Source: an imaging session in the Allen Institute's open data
# Some interneurons shift their activity into the gaps between new images

A mouse watched eight presumably unfamiliar photographs flash on and off for an hour. In the first minutes, one group of inhibitory neurons in its visual cortex mostly waited for each picture and then responded. A quarter of an hour later the same cells were climbing during the grey gap, before the picture arrived. A neighbouring group largely kept its original timing. A similar contrast is known between whole sessions with new and with long-familiar images. Here a shift in that direction unfolded within minutes.

It did so in a mouse that earned little and largely gave up on its task after twenty minutes. The session therefore shows how much structure cortical inhibition has with few rewards: which cells follow images and which fill the gaps, how they are arranged in depth, and how strongly they mark a change that the animal no longer reports.

## The circuit and the experiment

Inhibitory interneurons control when and where the excitatory cells of the cortex can fire. Parvalbumin (PV) cells inhibit cell bodies, and somatostatin (SST) cells inhibit dendrites. Cells containing vasoactive intestinal peptide (VIP) mainly inhibit other interneurons, especially SST cells, which inhibit them in return. Layer 1, just beneath the surface, has its own interneurons among the fibres that bring feedback from other areas.

In this five-month-old female mouse, all these classes could express the calcium indicator jGCaMP8s. A two-photon microscope followed 588 of their cell bodies in primary visual cortex, about 9.5 times a second. They lay in eight stacked planes from 38 to 320 µm deep, nominally from layer 1 to around the top of layer 4. Nothing in the recording identifies a cell's molecular class, so every such assignment below is a guess.

An image appeared for a quarter of a second, every three quarters of a second. It repeated until it was swapped for another, and a lick within 0.75 seconds of the swap earned water. On 179 occasions a flash was omitted. Five minutes of grey screen came before and after the task, and a 30-second film played ten times at the end. In this protocol the session introduces a new image set, although the mouse's earlier exposure could not be checked.

The mesh of inhibitory fibres around the cells began to brighten about 35 ms after each flash, strongly enough to make 98% of cells look image-driven under the usual correction. The numbers here have that glow subtracted in full, which leaves 79% rising after flashes and 10% falling. Response sizes are percentages of a cell's average brightness.

## Gap cells and image cells occupy different depths

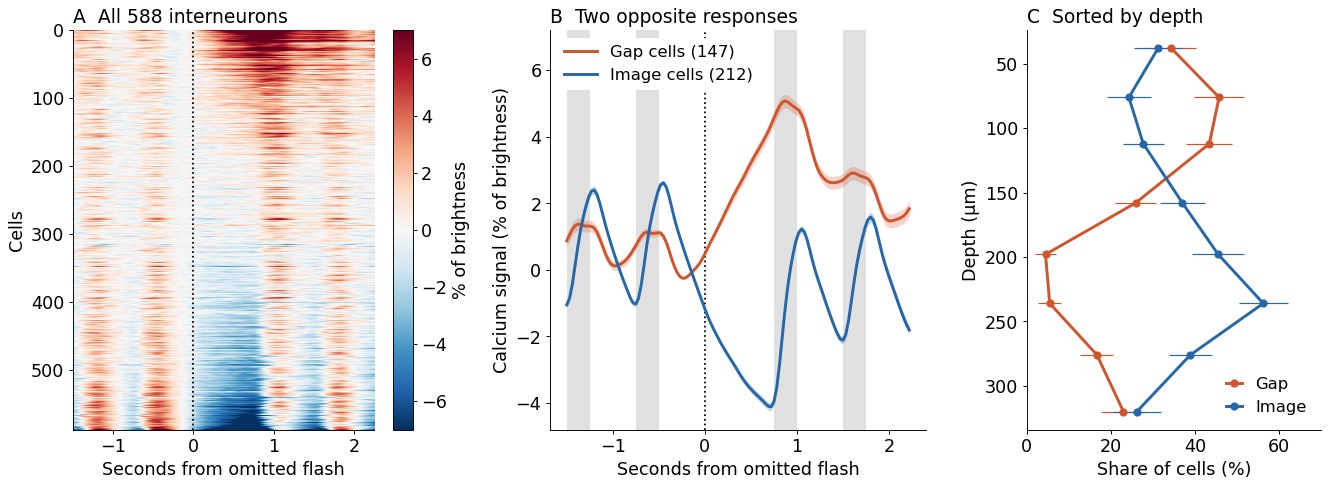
An omitted flash sent interneurons in opposite directions (panels A and B; grey bars mark images). A quarter of them, 147 cells, climbed through the blank by an average of 3.8%. I will call them gap cells. Another 212 fell by the same amount. Nearly all of these were excited by ordinary flashes, so I will call them image cells. The remaining 229 did neither reliably. The two groups are the ends of a continuum, on which cells shifted somewhat over the hour. Responses to alternate omissions correlated at 0.96 across cells, but early and late responses at 0.70.

The mixture changed sharply with depth (panel C). Gap cells made up 41% of interneurons between 38 and 112 µm, but only 5% at 198 to 236 µm, where image cells made up 51%. Unexpectedly, gap cells reappeared further down, forming 19% of cells at 276 to 320 µm, with ramps half as large. Leakage between simultaneously scanned planes is an unlikely cause. Only 4 of these 29 deep cells lay directly beneath a cell in the partner plane.

The grouping existed before the first image appeared. On the opening grey screen, 81% of grouped cells fluctuated more closely with their own group in other planes than with the opposite group. On the closing grey screen, 89% did. This points to lasting differences in wiring or cell class.

VIP cells are known to ramp during omissions in this task (Garrett et al., 2020, eLife) and are concentrated in the upper layers, so they probably supply many of the superficial gap cells. The image cells probably include PV and SST cells. The deep gap cells may be a different class altogether.

## A missing flash lets an ordinary climb continue

A cell that rises when a flash goes missing might be reporting a failed prediction. Two observations favour a plainer account.

First, gap cells began to climb before anything had gone wrong. Their signal turned upward about a quarter of a second before each flash was due, whether or not it came. By the due moment it was already rising at 4.7% per second, and through an omission it continued at a similar 5.3%. Across all interneurons, the ordinary pre-flash rise predicted the omission response closely (correlation 0.80). Because calcium clears slowly, such a climb could reflect steady rather than accelerating firing.

Second, gap cells stayed active when the flashes stopped for good. They peaked about 7 seconds after the task ended and averaged 10% above their task level between 5 and 30 seconds. Two to five minutes later they were still about 3% above it, while image cells had sunk by 5.5%. This happened only once, and the lasting part is the better evidence. Gap cells also surged by 8% in the ten seconds after the flashes first began, so any abrupt transition may rouse them.

A likely mechanism is release from inhibition: each image would recruit cells that restrain the gap cells, and the restraint would fade during the blank. Ordinary flashes did cut the climb short, although a changed image first gave it a brief push, so gap cells probably receive visual excitation as well. Electrical recordings in the same task likewise found that visual cortical neurons ramp straight through an omission, without a distinct response when the image was due (Nitzan and Buzsáki, 2025, Science Advances). With a fixed rhythm, a contribution from expectation remains possible.

## The pre-flash ramp builds within a quarter of an hour

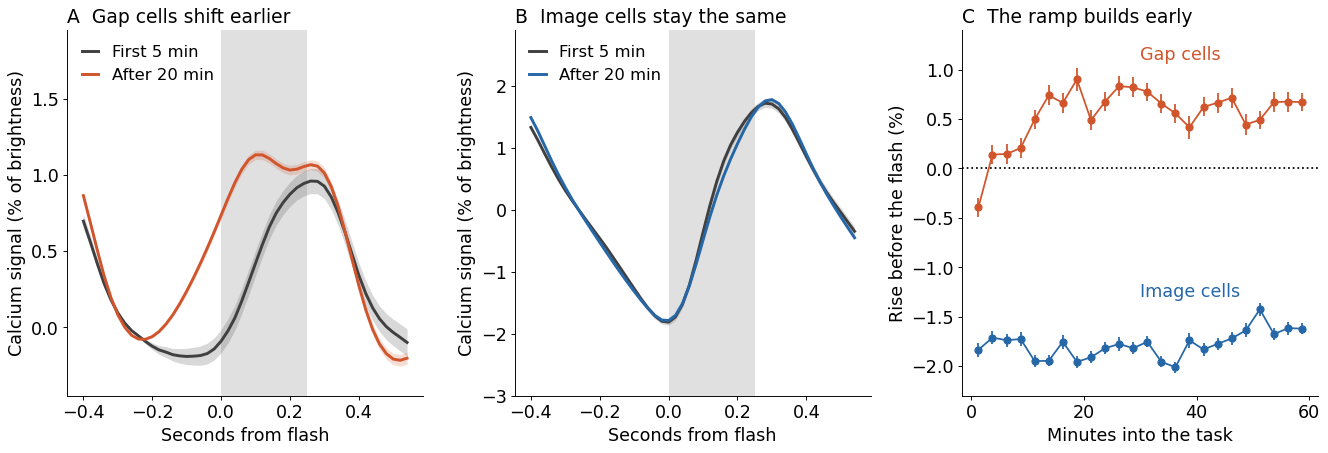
In the first five minutes, the average gap cell stayed flat before the flash and rose after it (panel A). Its change over the last quarter-second of grey was −0.13%. That became +0.18% in the next five minutes and +0.70% between minutes 10 and 20, and then settled at 0.64% (panel C). The transition had a time constant of about 5 minutes, with a 95% interval of 3 to 7. Individually, 23 gap cells ramped reliably in the first five minutes, compared with 41 to 62 in every five-minute period after the tenth minute. Cells chosen on the first ten minutes' omissions alone began with a small ramp, 0.2%, which also grew to 0.7% between minutes 10 and 20.

The average image cell barely shifted (panel B). Its flash response was 2.6% in the first five minutes and 2.6% after the twentieth. The surrounding fibres did shift in the gap cells' direction, so with their glow left in, both groups appear to move. Gap cells moved about 0.7 percentage points further than image cells either way, although the moment at which their ramp turned positive depended on the subtraction.

The focus drifted by 7 to 14 µm over the session, but that does not explain the ramp. The shift appeared in all eight planes, and in cells that brightened as well as cells that dimmed. It also appeared in the 39 gap cells whose brightness was steadiest.

Running is a more serious rival, because the mouse sped up from about 7 to 20 cm/s over the first half hour, and faster running went with steeper ramps. At matched speeds and without licking, the ramp still grew, from about zero to 0.4 or 0.5%. That is half to two thirds of the full effect. The omission response also grew, from 2.5% in the first ten minutes to 4.2% in the last thirty, but this growth could not be separated from running.

Garrett and colleagues found that VIP cells are driven by novel images, whereas with familiar images they are suppressed and ramp between flashes. My guess is that the gap cells here were taking the first steps from one mode to the other, as the excitation evoked by novelty wore off. If so, familiarity starts to retime these cells within minutes and needs few rewards. The alternative is that they settle like this at the start of any session as arousal changes. A familiar-image session from the same mouse would distinguish the two.

## Interneurons keep marking changes after the mouse stops reporting them

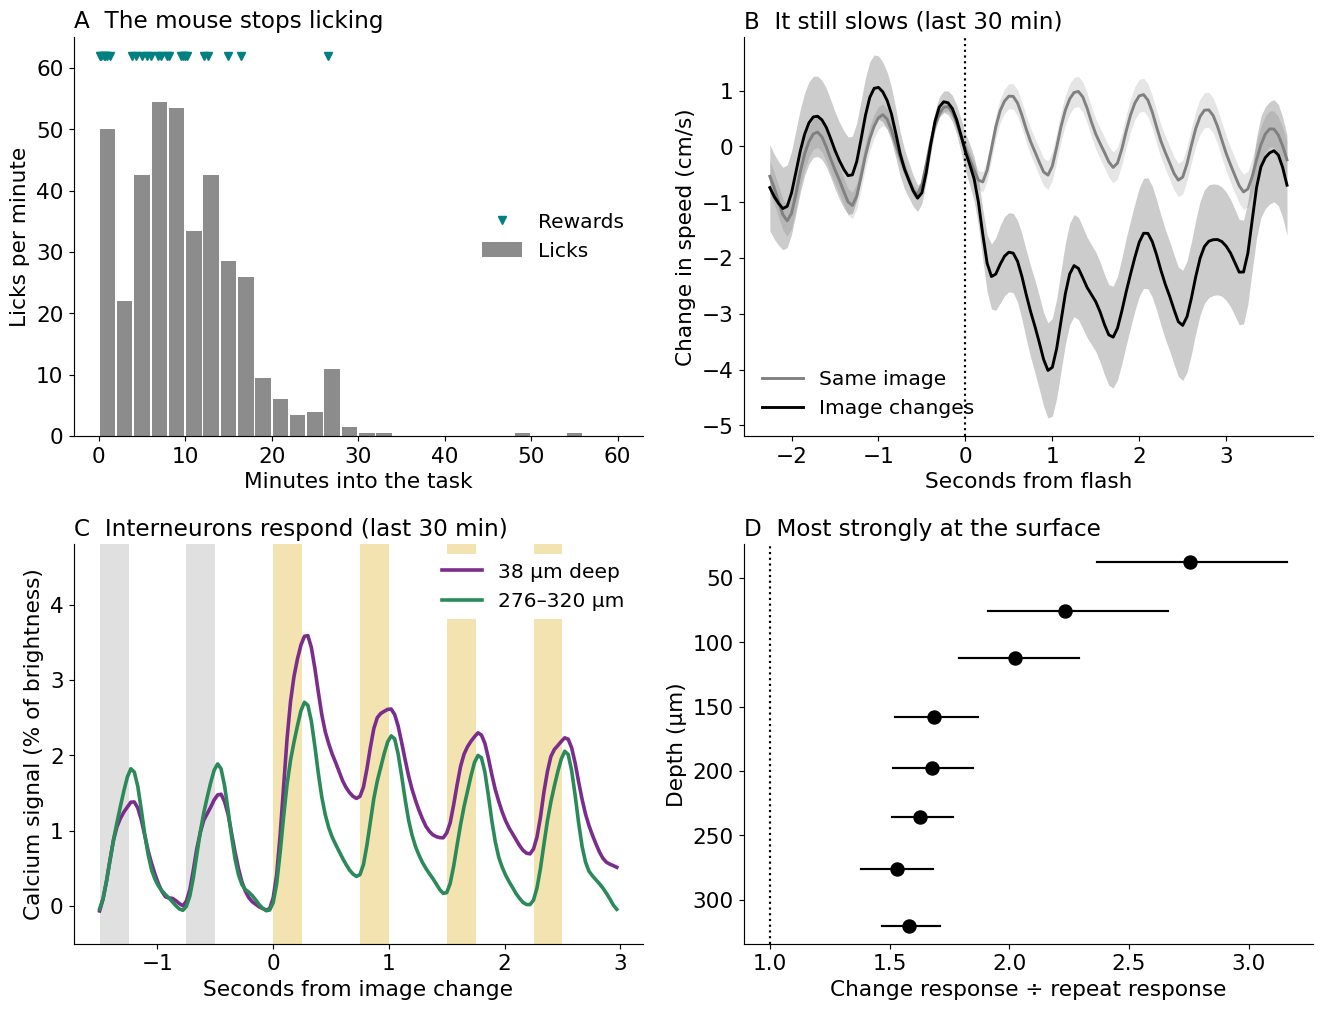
The mouse caught only 19 of 284 changes, after five free rewards at the start. Yet it could tell the pictures apart. In the first 18 minutes it licked within 1.5 seconds of 40 of 48 changes (83%), against 42% of comparable repeats, but more than half of those responses came too late to be paid. Its licking then dwindled. In the last half hour it licked four times and caught none of 175 changes (panel A).

Its interneurons marked the changes regardless. Over the session, the first flash of a different image evoked 1.8 times the response to the preceding repeat. In the last half hour, with no licks nearby, the ratio was 1.9. The population pattern in that period was enough to detect 89% of changes, on trials not used to build the detector, at a cost of 5% false alarms.

The change also reached the animal's legs. In the last half hour it slowed by 2.9 ± 0.8 cm/s, from about 22 cm/s, after a change, and not after a repeat (panel B). One image was especially effective, but the slowing survived without it. The slowing did not produce the neural response: on the 65 late changes when the mouse kept its pace or sped up, the interneurons still doubled their response. Nor did the size of their response predict how much it slowed.

Changes thus still registered in visual cortex and still affected movement. Since the mouse had discriminated the same pictures earlier, it had probably lost motivation, perhaps because so many licks went unrewarded.

## The shallowest interneurons favour change most

Cells at 38 µm responded 2.75 times as strongly to a change as to a repeat. The ratio fell to 2.1 at 76 to 112 µm, 1.7 at 158 to 236 µm and 1.55 in the two deepest planes (panels C and D above; yellow bars mark the changed image). The extra response to each flash was largely gone by the second presentation, although the shallowest cells stayed at a raised level for about five seconds.

The gradient was not simply a result of having more gap cells near the surface, because it held among image cells alone. Calcium left over from earlier flashes does inflate these ratios. Allowing for it, image cells gave 1.85 at the surface and 1.2 at the bottom. The surrounding fibres showed a weaker and less orderly gradient, from 1.8 at the surface to 1.4 or 1.5 deeper down.

Synapses that weaken with repetition can account for change responses in this task (Hu et al., 2021, PLoS Computational Biology), since a different image arrives through rested inputs. Such weakening could accumulate as signals pass upward from the input layer. Alternatively, feedback to layer 1 could add a signal of its own. Either way, the interneurons nearest the top of excitatory cells' dendrites were the most biased towards what had just changed.

## Broadly tuned cells still identify the picture

Many interneurons responded to each image, and few were active in isolated bursts. Of 464 cells that rose after flashes, 240 did so for all eight images. Their median sparseness was 0.16, on a scale where 0 means equal responses to every image and 1 means a response to only one. Most signals swung almost symmetrically about their mean, as expected of cells that fire continually. Slow drift aside, only 19 cells had the strongly lopsided signal, with skewness above 1, that occasional large events produce.

Yet 96% of interneurons were reliably more active during some images than others, and their small preferences added up. Thirty randomly chosen cells identified the image on 73% of held-out flashes, and the full population on 96%, against a chance level of 12.5%. Interneurons that pool many nearby excitatory cells, each with slightly different weights, would behave like this.

The pattern also outlasted its image. It retained 55% of its strength 0.75 seconds after a change and 25% after 2.25 seconds, so the incoming image took over only at its second flash. This resembles a short-term memory, but slow clearance of calcium is the likelier cause. The old pattern faded at the same rate whether a different image or a blank followed, and in the surrounding fibres the incoming image took over within 0.2 seconds.

## Vision separates the groups while a slow influence moves both

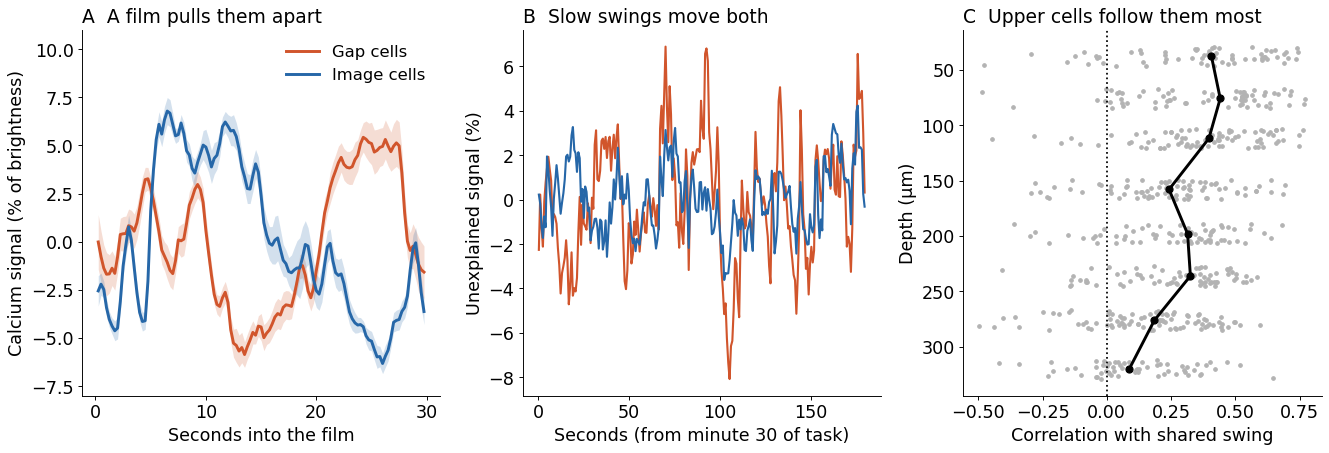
The film drove 86% of interneurons reproducibly, and gap cells followed it nearly as faithfully as image cells. The two groups preferred different scenes (panel A). Their average time courses correlated at −0.52, whereas random divisions of the same cells always agreed positively. The division therefore matters without any flashing rhythm. It need not be a true opposition, because one short clip holds few scenes, and sliding the two time courses past each other gave as negative a value one time in five. VIP and SST cells are known to prefer low and high contrast respectively (Millman et al., 2020, eLife), which could explain the difference. The film's contrast could not be measured here.

If the groups only inhibited each other, their spontaneous fluctuations should be opposed. Instead they rose and fell together. The correlation was +0.42 for variations between film repeats, and +0.65 during the task once images and running were accounted for (panel B). One shared swing, lasting several seconds, moved 85% of cells in the same direction and carried 13% of the unexplained variance. Cells in the upper three planes followed it with a median correlation of about 0.4, compared with 0.09 at 320 µm (panel C). The fibres carried it equally at every depth, so this gradient depends on removing their glow: the usual correction gives 0.5 and 0.23, and uncorrected signals show no gradient. Cells that drifted into focus and cells that drifted out followed it alike, which argues against vertical brain movement, though not against changes in blood flow.

Running speed explained only 2% of a typical cell's flash-to-flash variance, against 14% for the image sequence. That does not contradict the well-known effects of locomotion on interneurons, because this mouse was moving 95% of the time and offered almost no rest for comparison. The shared swing may reflect arousal varying within a running animal. Interneuron types with more axon in layer 1 are known to be more active during arousal, possibly because of their acetylcholine receptors (Bugeon et al., 2022, Nature). No pupil or eye measurements were available to test this.

In this one mouse, then, the upper hundred micrometres or so of cortex held the interneurons most sensitive to gaps, to changes and probably to slow internal swings. Those about 200 µm down mainly followed the picture on the screen. Over the hour, the image cells largely kept their timing, while the gap cells moved ahead of the flash.

